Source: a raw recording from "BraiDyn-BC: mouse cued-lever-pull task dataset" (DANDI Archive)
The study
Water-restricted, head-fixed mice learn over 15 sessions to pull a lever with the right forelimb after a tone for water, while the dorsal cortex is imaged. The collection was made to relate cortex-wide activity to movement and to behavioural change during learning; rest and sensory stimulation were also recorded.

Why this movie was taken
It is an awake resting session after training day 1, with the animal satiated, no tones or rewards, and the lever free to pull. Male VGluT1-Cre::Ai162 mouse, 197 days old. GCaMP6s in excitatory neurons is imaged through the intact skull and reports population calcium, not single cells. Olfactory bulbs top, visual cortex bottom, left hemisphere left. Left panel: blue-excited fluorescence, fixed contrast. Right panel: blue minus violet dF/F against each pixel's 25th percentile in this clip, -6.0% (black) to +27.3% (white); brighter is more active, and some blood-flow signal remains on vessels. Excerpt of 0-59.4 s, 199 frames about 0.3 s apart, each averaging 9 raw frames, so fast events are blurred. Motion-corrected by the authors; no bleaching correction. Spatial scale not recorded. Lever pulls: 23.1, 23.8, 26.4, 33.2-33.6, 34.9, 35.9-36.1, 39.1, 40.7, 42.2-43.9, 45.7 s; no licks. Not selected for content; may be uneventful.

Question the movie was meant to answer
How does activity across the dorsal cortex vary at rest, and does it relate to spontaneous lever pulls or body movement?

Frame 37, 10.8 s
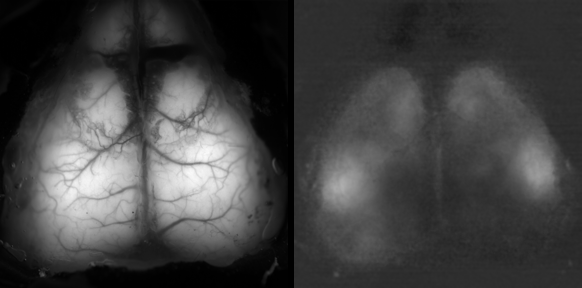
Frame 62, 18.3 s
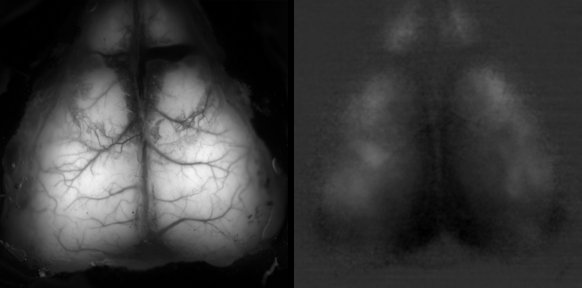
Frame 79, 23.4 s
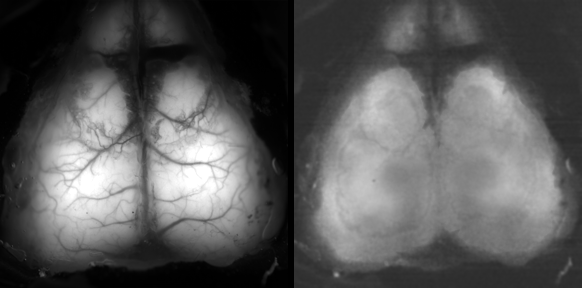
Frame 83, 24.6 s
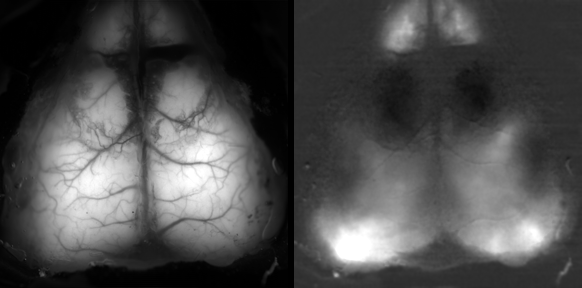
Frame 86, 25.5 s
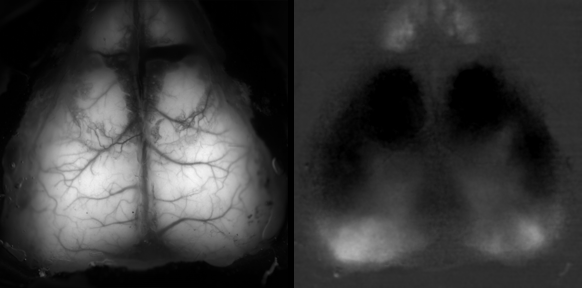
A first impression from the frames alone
Two neighbouring somatosensory territories trade places: each is the dark hole in the other's active state. Seen: the same round island is a sharply spared hole while frontal, lateral somatosensory and retrosplenial cortex are active (6.6, 13.5, 16.8, 49.2, 53.7 s), yet it is the brightest cortex at 39.0 s. Conversely, the lateral patch that is bright at 10.8, 47.4 and 53.7 s becomes a discrete dark oval at 41.7 s while the medial limb-parietal field is bright. Close-ups place each territory at nearly the same site in both states. The notes describe the islands as lagging or sparing, but not this reciprocity. Inference: whisker or face behaviour and limb or trunk behaviour may drive the two territories in turn, or they may compete through inhibition or thalamic gating. Some fluctuations raise both (23.4 s), so the exclusion is not obligatory.

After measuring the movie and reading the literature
Body movement biases which touch-cortex zone stands out
In six one-minute clips from four head-fixed mice, two neighbouring zones of probable touch cortex mostly brightened together, but the inner zone gained relative to the outer one when the body moved, so that one could look like a dark hole beside the other without a true see-saw in activity.

The two patches do not trade places in absolute activity. In the main clip the round medial island and the lateral patch rise and fall together (raw r +0.41; 9 opposed frames against 60 same-sign ones), and raw correlation is never negative in six movies from four mice. Nor could the full-session, atlas, violet-channel and video tests be run.

What is seen is relative. Once the shared cortical swing is removed, the main-clip pair is opposed (-0.51 to -0.60), and each patch's contrast against its own surround gives -0.59: 22 of 199 frames show an island hole with a lateral bump, 18 the reverse. Left-island hole and bump usually fall at nearly the same site; the dark lateral oval overlaps the bright patch but sits 12-14 pixels forward. One cited frame fails: at 49.2 s both patches are dark. The 'holes' at 53.7 and 41.7 s remain above baseline.

The opposition recurs in 4 of 5 other movies but not in mouse #130. Only 2 of those 5 show both configurations often. It is part of a frontal-lateral versus medial-posterior axis; typically about a tenth of equally spaced pairs are as opposed.

Body movement biases this axis. Island minus lateral rises with the load sensor in 6 of 6 movies (r 0.60-0.94). Split at median load, 183 of 227 island-bump/lateral-hole frames are moving and 69 of 89 of the opposite kind are quiet, although the latter fails in the day-7 task movie. Other pairs also track load: 1-26% of distance-matched pairs do so as strongly. The lateral patch falls in absolute terms with movement in only 3 of 6 movies, so it is more often outpaced than shown to be silenced.

Movement is not sufficient. Opposition remains within quiet frames in 4 of 6 movies and after regressing load in 5 of 6. Small whisker or limb movements missed by a 2 s load average are the natural candidate, and local competition is another; neither is tested. Area names are also inferred.

The display scale cannot create this, but nine-frame averaging, short clips and the clip-based baseline limit timing, independence and absolute levels. Blue-only traces agree in sign.

The source passages read do not report it. The nearest result is opposite modulation of limb and barrel cortex by running in voltage imaging (PMC5883328). What is left here is a calcium description of the paired patterns in four mice, a new case of a known state dependence.

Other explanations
A. Local competition, inhibition or thalamic gating. For: opposition survives in quiet frames in 4 of 6 and after load regression in 5 of 6, and after frontal and visual regression in 6 of 6 (-0.58 to -0.79). Against: raw r positive in 6 of 6; with only frontal added it weakens (-0.08 to -0.64); in 11 of 12 hemispheres 2-14% of matched pairs, and in one 60%, are as opposed; strong regression breeds negative values. About 10%.

B. Product of global-signal removal. For: the sign of the raw correlation reverses only then, which meets the reader's refutation clause as far as raw fluctuations go. Against: both configurations are visible in untouched frames, centre-minus-ring contrast is opposed without global removal, and the difference follows an independent sensor. About 10% as the whole account.

C. Blood flow, motion or subtraction artefact. Against: same sign in blue-only traces and bilateral shapes. Blue itself contains blood signal and violet alone is unavailable, so not fully excluded. About 5%.

D. Whisker, face or fine limb behaviour too small or fast for the 2 s load signal. Fits the opposition left within quiet frames; untested without video. About 15%.

E. A sequence in which the lateral patch leads the island by up to about 0.3 s (main raw r 0.40 at +0.3 s, 0.24 at -0.3 s). A contributor at onsets, not a full account.

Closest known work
Nearest: PMC5883328 (opened), Shimaoka et al. 2018, wide-field voltage imaging: running correlates with depolarisation of limb sensorimotor cortex (significant, n = 17 mice) and hyperpolarisation of barrel cortex (n = 14). Same: opposite limb/barrel relation to movement. Differs: voltage, treadmill, limb ROI at the sensory-motor border; no frame-by-frame hole/bump pairing in the passages read. Left as new: only the GCaMP lever-rig description of paired hole/bump configurations, and relative opposition remaining in quiet frames in 4 of 6 clips.
PMC10986998 (opened): limb somatosensory areas contribute most to decoding behavioural state; no lateral opposition in passages read.
PMC10120783 (opened): S1 nodes most activated in steady walk and connectivity falls; no such reciprocity in passages read.
PMC8285666 (opened): whisker-evoked deactivation of orofacial sensorimotor cortex in trained mice; stimulus-evoked, different areas.
PMC13746218 / PMC13738511 (opened, abstract only): resting rotational mode in mouse cortex-wide calcium predicts lever pulls; overlap with this axis cannot be checked.

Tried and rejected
True push-pull in raw traces: rejected (opposed in 9 frames, same-sign in 60). Pair-specific exclusion: not supported. Movement as the complete explanation: rejected by a check. Movement actively lowering the lateral patch: 3 of 6 movies only. Subtraction artefact: blue-only has the same sign. Chance: surrogates exclude it in 5 of 6 movies. Lever pull as selector: both territories rise around pull onset. PC removal gave unstable residual values (-0.23, -0.33, -0.69).

Display and excerpting: the linear display scale was inverted to percent, so contrast does not create the result. Nine-frame averaging blurs order and can merge successive events, so shared positive correlation and lags are affected. Baseline is each pixel's 25th percentile in a 59 s clip: it shifts the absolute 'above/below baseline' level and the dF/F scale but not a trace's correlations. A minute per clip leaves few independent movement bouts; the full 18,000-frame session was not available. Lateral ROI lies near the curved brain edge. ROIs in other mice were placed from outline landmarks (same mouse: vessel registration r 0.92, 0.84); shifting the lateral ROI by 8 px keeps partial r at -0.49 or lower in 5 of 6. No searches left for locomotion-dependent remapping.

